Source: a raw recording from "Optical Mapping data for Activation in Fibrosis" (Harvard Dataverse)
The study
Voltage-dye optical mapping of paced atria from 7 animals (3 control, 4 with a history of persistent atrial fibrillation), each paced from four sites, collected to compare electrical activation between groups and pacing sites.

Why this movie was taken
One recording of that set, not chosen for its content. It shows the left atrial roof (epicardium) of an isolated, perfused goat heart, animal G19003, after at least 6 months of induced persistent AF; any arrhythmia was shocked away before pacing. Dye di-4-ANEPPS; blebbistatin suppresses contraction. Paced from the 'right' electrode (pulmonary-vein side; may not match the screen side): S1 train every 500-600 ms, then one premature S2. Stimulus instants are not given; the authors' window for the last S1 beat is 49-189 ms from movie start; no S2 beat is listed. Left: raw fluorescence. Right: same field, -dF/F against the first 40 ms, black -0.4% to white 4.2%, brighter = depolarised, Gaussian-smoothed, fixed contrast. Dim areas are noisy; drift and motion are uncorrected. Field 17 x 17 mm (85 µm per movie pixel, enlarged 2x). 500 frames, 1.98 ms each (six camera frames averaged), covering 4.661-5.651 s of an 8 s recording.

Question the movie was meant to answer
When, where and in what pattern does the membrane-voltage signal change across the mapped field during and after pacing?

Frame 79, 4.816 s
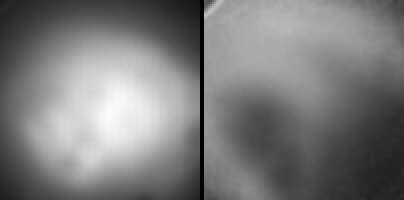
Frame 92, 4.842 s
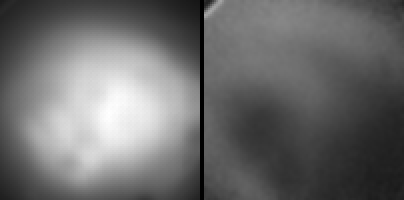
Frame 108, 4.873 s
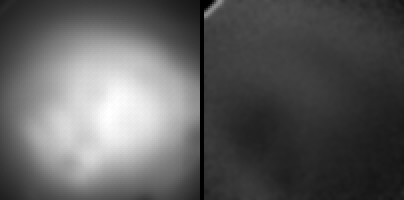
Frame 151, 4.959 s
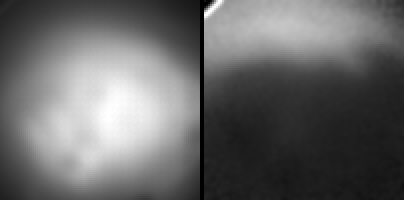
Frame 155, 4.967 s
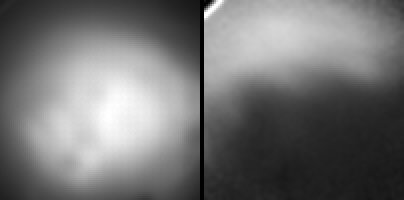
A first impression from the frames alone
A probable S2 response stays local, and a wave from another side then starts a sustained tachycardia. Frames: about 149 ms after S1 a patch roughly 3 mm wide at the S1 site brightens slightly (still faintly visible at 4.887 s) and fades with no front leaving it. By 4.926-4.931 s a front enters from the far edge, and four more waves follow from that side. Inference: local block with conduction by a longer route would start re-entry. At the 0.4-0.7 m/s seen on fast paths here, 45-50 ms allows a detour of about 18-35 mm, plausible for an atrium. Second possibility: the far side of the band was last filled by S1 near 4.782 s, about 145 ms before the new entry, which is close to the later cycles of 142-159 ms. The tachycardia's first turn could therefore descend from the S1 wave itself, with S2 coincidental.

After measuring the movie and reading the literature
Early stimulus fails locally; arrhythmia enters from elsewhere
In one recording of one goat atrium, what looks like a pacing pulse about 150 ms after the last regular beat only flickered at its electrode, and about 38 ms later a wave entered from another edge of the field and began a repeating fast rhythm.

What cannot be tested comes first: there is no stimulus record, electrogram, repeat of this interval or view beyond 17 mm. This is one event in one movie, so cause is inferred.

After the last regular beat, a patch of left atrial epicardium brightens again where that beat began. With each pixel's own repolarisation subtracted it remains: 0.21 % against a residual SD of 0.007, about 3 mm wide, starting at 218-220 ms. It reaches 9 % of the S1 amplitude and decays with a time constant near 10 ms. Distances within 2.5 mm peak together, so no front is seen leaving.

A dark lobe lies to its lower right, as at S1 onset. A template from S1 alone matches this event at 0.84 and nothing else after S1 above 0.40. The lobe alone in a single-frame test was weak. Paired depolarisation and hyperpolarisation are what a pacing pulse is known to produce (PMC3590574). I infer a stimulus about 150 ms after S1 that did not capture the visible tissue, then about 82 % repolarised.

About 38 ms later a wave crosses the top edge. Four more follow, 158 shortening to 143 ms apart. The reader's sequence is right, 1 of 1.

Causation is open. The wave follows the only visible premature stimulus, and a weak bump grows at the right edge afterwards, larger than other between-beat bumps and absent at five control sites. It could be escaping excitation, or rebound or scattered light. Against causation, the top edge is re-entered about 155 ms after S1 left it, close to later cycles, so S1 may have returned by itself; an outside focus also fits.

The nearest paper, PMC8496790, very probably describes this recording: right-paced activation appeared from the top, earlier than the programmed S2, was assumed spontaneous AF and was excluded. Table 1 has its one NA there; that animal's other limits are 160-180 ms. What is left as new is the failed stimulus response. It weakens 'spontaneous' without overturning it. Their timing remark counts against my reading unless the logged interval was wrong. Injected stimulus copies were recovered at 230-285 ms, where none exists, but not at 301-317 ms.

Spatial smoothing (one pixel), 1.4-ms smoothing and six-frame averaging can blur the patch's size and onset by about a frame, but would not create a patch at the S1 site with an S1-like lobe. The one-second excerpt hides earlier beats and the tachycardia's end; projection hides deep layers.

In 0 of 5 other movies did I see this sequence, by inspection only; the template search failed its own positive control there.

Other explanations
1. The first turn descends from S1, S2 coincidental (about 28 %). For: top edge re-entered about 155 ms after S1 left it, against later cycles of 143-158 ms. Against: needs chance timing; the return path is outside the field.

2. Spontaneous focus or AF onset, S2 coincidental (about 22 %). For: the authors' stated assumption for apparently this recording. Against: their reason was activation earlier than the programmed S2, yet a stimulus-like event is visible 38 ms before the wave. If their logged S2 was later, a second mark is expected. Patterns injected at 230-285 ms were recovered (r 0.77-0.85), and none is present there, which excludes a like-sized second stimulus at couplings of about 160-215 ms. Injections at 301-317 ms were not recovered, so a later, masked S2 remains possible.

3. Other or unresolved onset (about 5 %).

4. For the patch: noise, motion or glare (under 5 %). Against: about 28 times the residual SD, S1 site, match to an S1-only template.

5. For the right-edge bump: rebound, scattered light or drift (about 50 %). For: small and at the boundary. Against: exceeds the pre-stimulus level, larger than other between-beat bumps, absent at 5 of 5 control sites.

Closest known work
- Nearest: PMC8496790 (opened): same dataset (inferred) and apparently the same beat. Same: activation from the top, not the electrode, read as AF onset. New here: only the stimulus-like, non-spreading response 38 ms earlier, its 148.5 ms coupling, and the weak right-edge bump.
- PMC3590574, Kandel and Roth (opened, passages): adjacent depolarised and hyperpolarised regions, failed make response in refractory tissue, break excitation. Same kind of response; differs in being mainly bidomain modelling of unipolar stimuli, with no arrhythmia induction in goat atrium.
- PMC4461281 (abstract only): such regions around a pacing electrode.
- PMC4729779, Angel 2015: not in the open collection; known only through Lange's summary.

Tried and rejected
- Patch as noise or fit bias: rejected.
- Slow active spread: centroid drifts about 0.7 mm up-left during decay, but rings peak together. A very weak decremental spread is not excluded.
- A brief rise at the dim top-right corner near 218 ms as an earlier wave: noisy, does not propagate.
- A second, later stimulus: none at 230-285 ms where injected copies are recovered; not testable near 301-317 ms. The injected copy came from this event itself.
- First template, built from the event: circular, replaced by the S1-only template.
- Lobe-only single-frame test: weak, z -2.1.
- Raw left panel for the right-edge bump: 8-bit steps too coarse.
- Stimulus search in other movies: positive control failed, uninformative.

